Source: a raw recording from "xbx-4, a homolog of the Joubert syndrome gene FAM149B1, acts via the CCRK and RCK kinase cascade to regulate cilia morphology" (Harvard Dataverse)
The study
The authors examine XBX-4, the worm homolog of the Joubert syndrome protein FAM149B1, in sensory cilia. They film GFP-tagged XBX-4 in amphid, phasmid and AWA cilia of live wild-type animals and dyf-18 mutants (DYF-18 is the worm CCRK kinase), for kymographs and particle velocities.

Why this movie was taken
It is one of many recordings, from a wild-type animal, at the phasmid cilia in the tail. The deposit includes recordings used for kymographs and others filed as not moving or discarded; which group this one belongs to is not stated. Grey is XBX-4::GFP, expressed from the xbx-4 promoter (promoter and tag order inferred from the file name); dendrites and tissue autofluorescence may also appear. Single plane, one channel (488 nm), 251 frames 0.301 s apart, 0 to 75.2 s, 0.133 µm per pixel, full field 512 x 512 pixels. No stimulus is recorded; age, immobilisation and orientation are unknown. Light smoothing, fixed contrast with gamma 0.5 (brightest spots may clip), no bleach correction. The stack was probably motion-aligned, so shifting black edges and whole-image jumps or rotations can be artefacts.

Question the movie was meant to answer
Where is XBX-4::GFP in wild-type phasmid cilia, and does any of it move along them during the recording?

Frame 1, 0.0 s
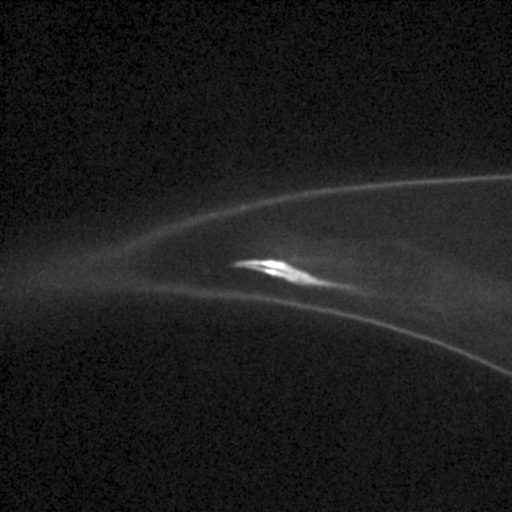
The tail's paired phasmid neurons, PHA and PHB, each send a dendrite rearward that ends in a sensory cilium near the phasmid opening, where it samples chemicals outside the animal. Cilia make no protein of their own, so IFT trains carry components in: in other worm work, kinesin-II and OSM-3 drive them tipward at about 0.7 µm/s in the middle segment, OSM-3 alone at about 1.3 µm/s in the distal segment, and dynein brings them back, at about 1.7 µm/s in phasmid cilia (PMC5331336). The recording asks where XBX-4 sits and whether it rides such trains or stays put. At 0.3 s per frame, a train would advance 0.2 to 0.5 µm between frames, so a bright one should be traceable.

XBX-4::GFP is already concentrated at the ciliated ends of what are probably the PHA and PHB dendrites of one side. Two closely apposed processes taper and converge toward the tail tip, as the two phasmid cilia do where their distal segments overlap. Each carries an intense, partly clipped patch about 5 µm behind the visible tip, probably at the ciliary base or in the proximal segment, and dims distally. The broader signal behind probably marks overlapping dendritic endings, leading into a fainter dendrite toward the body. The faint body outline is probably cuticle autofluorescence. One frame cannot separate moving from stationary protein.

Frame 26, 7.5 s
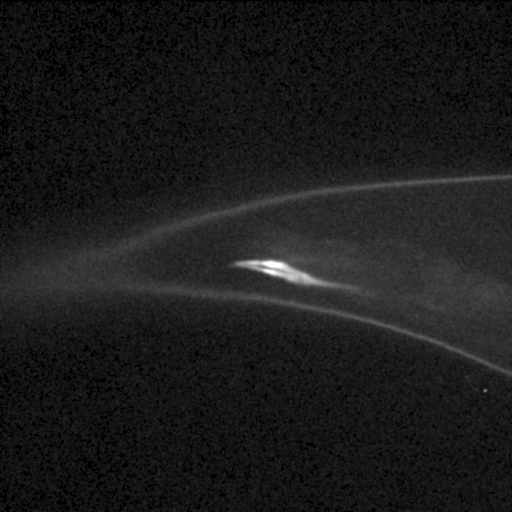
The phasmid cilia keep XBX-4::GFP in the same places over these 7.5 s: the strongest signal stays in the patch of each process, the distal parts remain dimmer, and the dendritic endings and dendrite stay labelled. XBX-4 therefore has a stable layout here, and neither cilium fills or empties. The first change is in brightness: the dendritic endings and dendrite have already lost about 15%, while the distal cilia have lost about 5% or less. Bleaching is the likeliest cause, although it would not by itself spare the distal cilia; the patches are still partly clipped, so their own loss is underestimated.

A fixed pattern does not mean the molecules are still. At the IFT speeds known from other worm cilia, a train could travel the roughly 5 µm from patch to tip within this interval, so balanced entry and return would leave the same picture as anchored protein. No discrete particle can be followed along either cilium, and a weak train would be hard to see against the clipped patches. The dimmer distal segments are the better place to look for one.

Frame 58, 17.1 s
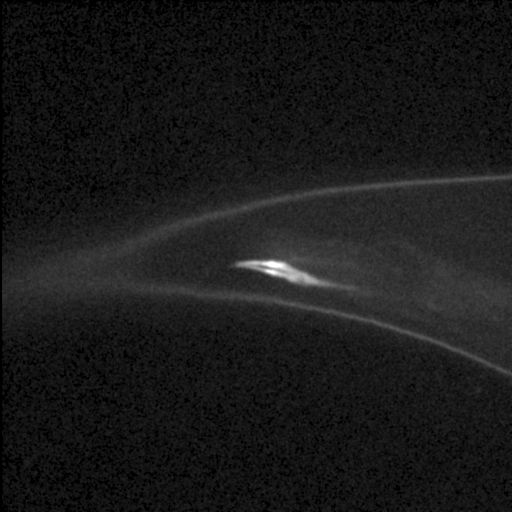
Both phasmid cilia hold their XBX-4::GFP pattern through 17 s: each keeps its strongest patch at the same level, with a dimmer distal part and a broad labelled region behind it. This is longer than an IFT train should need to run the length of a cilium at the speeds known from other worm work, so a few trains happening to pass cannot explain the patches. They are either a retained pool, perhaps bound to the axoneme or membrane, or a zone continually refilled as fast as it empties.

The fading is graded along the neuron. The dendritic endings and dendrite are down to about three quarters of their starting signal and the distal cilia to about 85 to 90%, whereas the last micrometre or so before the processes narrow to the tip is nearly unchanged. Bleaching probably drives the overall loss. The retained tip signal needs something more, such as a slow tilt that brings the tip into better focus or some net tipward delivery. No particle can be followed toward or away from either tip here, which leaves transport unresolved rather than excluded.

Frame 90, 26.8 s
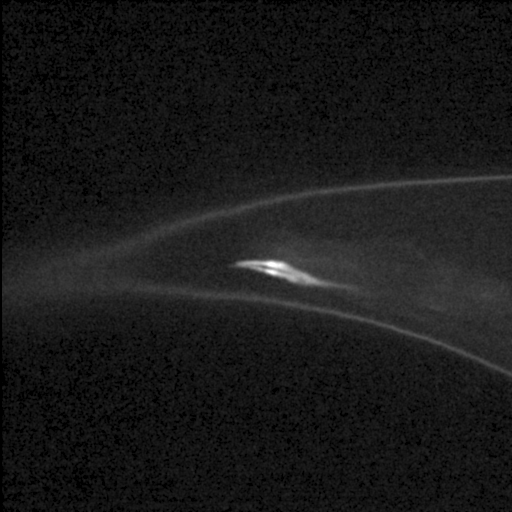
The phasmid cilia still hold XBX-4::GFP in the same layout. Both patches stay at their level along the cilia, the distal parts do not fill, and the dendritic endings and dendrite stay labelled. The endings have now lost about a third of their signal and the patches at least 15%, while the tip region keeps about 90%. No region gains signal outright, so bleaching explains the overall loss better than export.

The position of the patches narrows what they could be. Phasmid cilia are about 8 µm long (PMC11043347), and the two cilia run together from about 3.5 µm above the base, with the last 1 to 2 µm commonly bent out of focus (PMC5331336). Here the two processes merge about 4 µm beyond the patches and end 5 to 6 µm beyond them, as expected if the patches sit at or near the ciliary bases and the extreme tips lie out of plane. In sister wild-type recordings a similar bright node lies about 8 to 9 µm behind the visible tip. XBX-4 is therefore probably richest at the base or in the first part of the proximal segment, and the broad region behind is probably dendritic ending. A base-enriched pool could be anchored protein or cargo waiting to load onto IFT trains. No particle can be followed out of it here.

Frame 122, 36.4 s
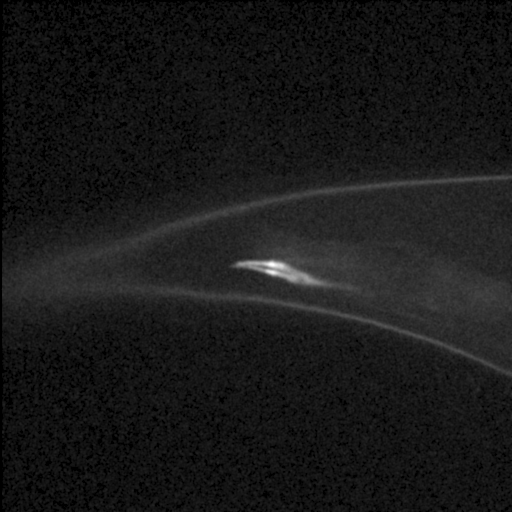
XBX-4::GFP keeps its layout in both phasmid cilia through 36 s, with no bulk movement of the patches toward the tips or back into the dendrite. The two patches stay side by side at the same level, the distal parts remain labelled but dimmer, and the dendritic endings still carry a broad signal.

The brightest core of each patch, especially in the process farther from the nearby body wall, now looks smaller. Almost no part of either patch is still clipped, and both have fallen to about 70% of their starting signal, so bleaching now shows as a shrinking core. The dendritic endings have lost nearly half. The tip region has lost very little, so its share of the total is rising although it does not brighten. A slow change in focus could do this, as the tail wall has crept several tenths of a micrometre relative to the cilia; net tipward delivery could too.

That both cilia keep their maximum at the same level suggests a shared structural or loading site, probably at the base or in the proximal segment. The slight unevenness along the distal parts does not form a particle that can be followed, so this interval neither shows IFT-like movement nor rules it out.

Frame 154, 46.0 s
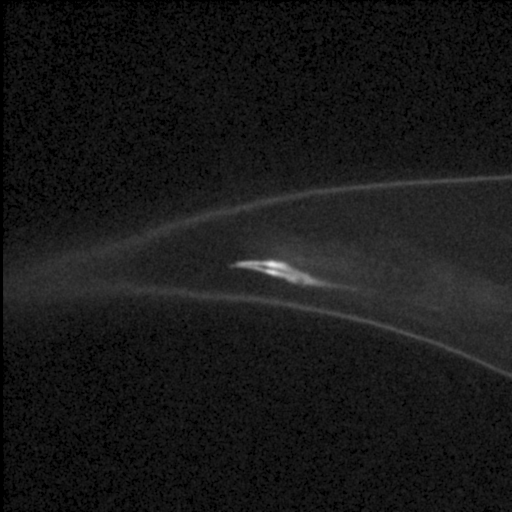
The phasmid cilia still keep XBX-4::GFP in the same layout at 46 s. Both patches stay side by side at the same level, and the distal parts remain labelled without filling. The patches are down to about 60% of their starting signal and the dendritic endings to under half, again with no outright gain toward the tips or in the dendrite, which fits continued bleaching better than export. The tip region still keeps about 90%. Uniform bleaching of fixed protein would dim every part by the same fraction, so either the tip has drifted toward better focus or the distal cilia are receiving XBX-4. The dimming alone cannot measure turnover, because the dendritic supply is presumably illuminated too. Bleaching one patch alone and watching for recovery would separate an anchored pool from an exchanging one.

A dim spot persists at one place within the dendritic endings, with about the same contrast as ten seconds ago. It is probably a fixed feature, such as a gap between the PHA and PHB endings or an organelle that excludes XBX-4, rather than a place where XBX-4 has just been lost. No IFT-like particle can be followed along either cilium.

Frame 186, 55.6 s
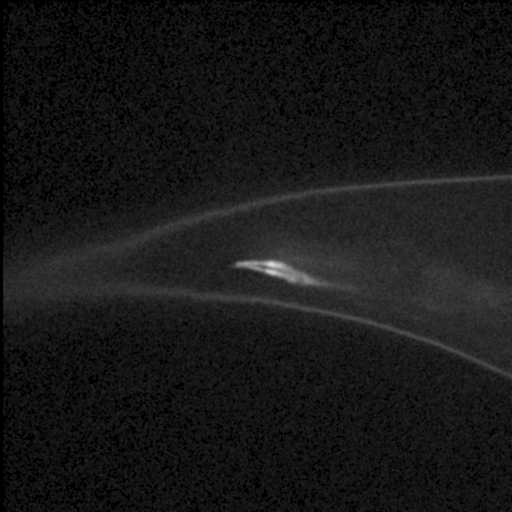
The phasmid cilia keep XBX-4::GFP in the same layout through 55.6 s. Both patches remain side by side at the same level, at just over half of their starting signal, and the dendritic endings are down to about 40%. A pattern that has lasted many times longer than an IFT transit should take points to a pool that is anchored or continually replaced, not to a passing wave of cargo.

The dim spot within the dendritic endings is still there and at least as deep as before, which supports a fixed gap or excluded organelle over local loss and refilling of XBX-4.

The thin end beyond the point where the two processes converge has lost about a third of its signal over several seconds, while the stretch just behind it is nearly unchanged. Its end has probably tilted out of the focal plane, as the last 1 to 2 µm of phasmid cilia often do (PMC5331336). Ciliary shortening or tip export is less likely, since the rest of each cilium holds its place and no signal gathers behind the tip. No particle can be followed along either cilium, so IFT-like movement remains undemonstrated.

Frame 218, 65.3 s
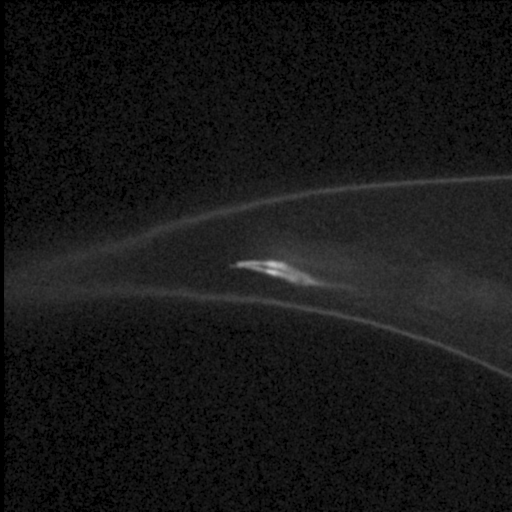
The phasmid cilia keep XBX-4::GFP in the same layout through 65 s, with both patches side by side at their established level and the distal parts still labelled but dimmer. The thin end beyond the point where the two processes converge, roughly 1 µm long, is still present, so the cilia have not shortened. It looks clearer at this instant, but averaged over a few seconds it stays at the lower level reached by 55.6 s. The clearer view is a brief fluctuation, not a return to focus or a delivery to the tip. The thin end may belong to only one cilium, if PHA and PHB differ slightly in reach.

The patch cores are dimmer, now a little under half of their starting signal, and slightly more so in the process nearer the convex body wall, without a matching gain in the dendritic endings or dendrite. Continued bleaching explains this better than export. The tip region just behind the thin end still keeps almost 90%, so the contrast between patch and tip keeps falling. The evidence still favours a maintained pool near the base, while IFT-like movement remains unresolved.

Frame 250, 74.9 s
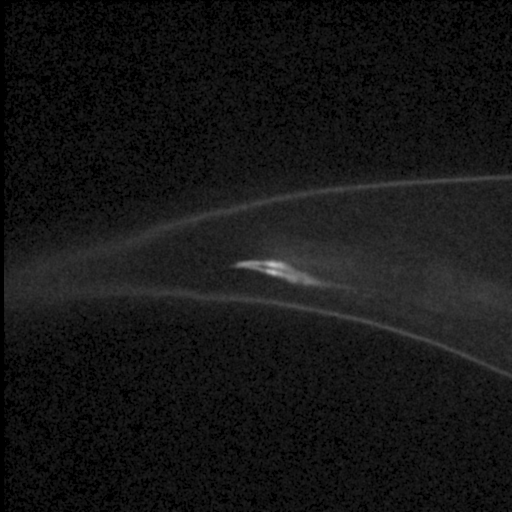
The phasmid cilia end the recording with XBX-4::GFP in the same places as at the start: richest in the two side-by-side patches, dimmer toward the tips, and present in the broad region and dendrite behind. The proportions have changed, though. The dendritic endings and dendrite keep only about a third of their starting signal, the patches at most about 40 to 45%, the distal cilia about half, and the tip region nearly 80%. Bleaching alone should not produce such a gradient. The tail wall crept up to 0.6 µm relative to the cilia over the recording, so a slow tilt toward focus at the tip is likely; net tipward delivery of XBX-4 remains possible.

The patches have kept their position for about 75 s, far longer than an IFT transit should take at speeds known from other worm work. That supports a maintained pool, either anchored or exchanging in balance. The published length and overlap of phasmid cilia place the patches near the ciliary bases, but without a base or transition-zone marker this stays an inference.

Followed frame by frame over the whole recording, neither distal cilium shows a clear moving particle. Small brightness fluctuations in the process farther from the nearby body wall drift tipward slightly more often than baseward, at roughly 0.5 to 1.2 µm/s, but this barely exceeds noise and is absent from the other cilium.

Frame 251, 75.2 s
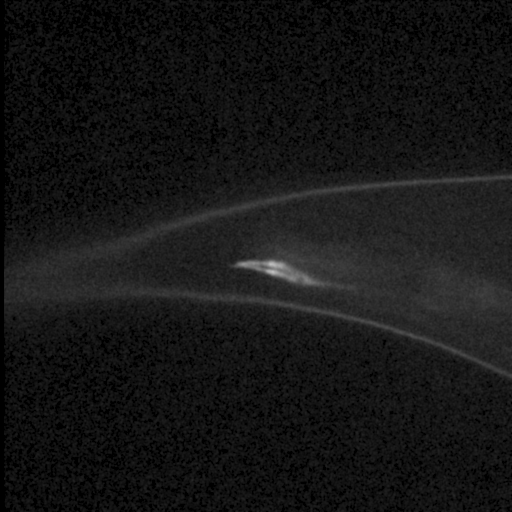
The phasmid cilia show no net redistribution of XBX-4::GFP over this last 0.3 s: both patches stay at the same level, the distal parts stay dimmer, and the dendritic endings and dendrite remain labelled. At the IFT speeds known from other worm work, a tipward train would advance only about 0.2 to 0.4 µm in this time, and no distinct spot can be matched across such a step in either cilium. One step is too little to exclude transport.

The pair does show how much the picture varies between neighbouring frames. The dim spot within the dendritic endings looks more distinct and the patch cores slightly softer, too quickly and with no matching gain elsewhere to suggest loss or export of XBX-4. The thin end does not change beyond its usual frame-to-frame scatter of about 15%. Single views of these small features are therefore weak evidence; the patch-enriched pool, held in place throughout, is the firm result.

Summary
PHA and PHB sample the outside through cilia at the ends of their dendrites. Cilia make no protein, so components must enter from the dendrite; in other worm work, IFT trains carry many of them in and back. Here XBX-4::GFP labels two side-by-side processes, probably one PHA and one PHB cilium. It is richest in a patch on each, about 5 µm behind the visible tips. It is dimmer distally and also fills a broad region, probably dendritic endings, leading into a fainter dendrite. Phasmid cilia are about 8 µm long (PMC11043347), overlap from about 3.5 µm above the base and often bend out of focus in their last 1 to 2 µm (PMC5331336), so the patches probably sit at or near the ciliary bases.

That layout persists to 75.2 s, many times longer than an IFT train should need to cross the patch-to-tip distance. XBX-4 is therefore maintained there, either anchored or replaced as fast as it leaves. Everything fades, but unevenly: the dendritic endings and dendrite fall to about a third, the patches to 40 to 45% or less, the distal cilia to about half and the tip region to nearly 80%. Bleaching explains the overall loss. The gradient needs a slow focus change, net tipward delivery, or both. The thin tip dims by about a third around 50 s and stays dim, probably from tilt. A dim spot in the dendritic endings is present throughout.

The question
The movie answers partly. Location is clear: XBX-4::GFP lies along both phasmid cilia, with a maximum at the same level in each, dimmer signal toward the tips, and more in the probable dendritic endings and dendrite. The base position is inferred from published lengths and sister recordings, not marked.

Movement is not shown convincingly. Kymographs of both distal cilia from all 251 frames contain no clear track. One cilium has a weak tipward bias at about 0.5 to 1.2 µm/s, about twice its standard error; the other has none, and neither shows clear return traffic. The same analysis of three sister wild-type recordings gave a stronger tipward signal, strongest at about 0.7 to 1.1 µm/s, so XBX-4 probably can move at IFT-like speeds in these cilia. Regular traffic of about 25 spots, each 5% as bright as the local cilium, would have stood out here; weaker or rarer transport would not, nor would movement inside the bright patches.

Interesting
1. The two patches stay level with each other, within about 0.2 µm. PHA and PHB may share a docking or loading site at the base; axonemal overlap or thickness could also brighten them. Confident of the alignment, unsure of the cause. Test with transition-zone and IFT markers, and bleach one patch to measure recovery.

2. Fading is steepest in the dendritic endings and shallowest at the tip. Clipping cannot explain it, since the endings were not clipped and clipping understates the patch loss. The tail wall crept up to 0.6 µm relative to the cilia, so a tilt toward focus at the tip is plausible; delivery of XBX-4 to the tip is the alternative. The sister recordings do not show so steep a gradient, which favours a cause particular to this animal. Confident of the gradient, low confidence in the cause. Test with z-stacks and photoactivation of XBX-4 in the patch.

3. The dim spot in the dendritic endings stays at one place in every frame, about a third dimmer than its flanks. It is a real fixed feature, perhaps a gap between the two endings or an organelle excluding XBX-4. Confident that it exists, unsure what it is. Test with a membrane marker and z-stacks.

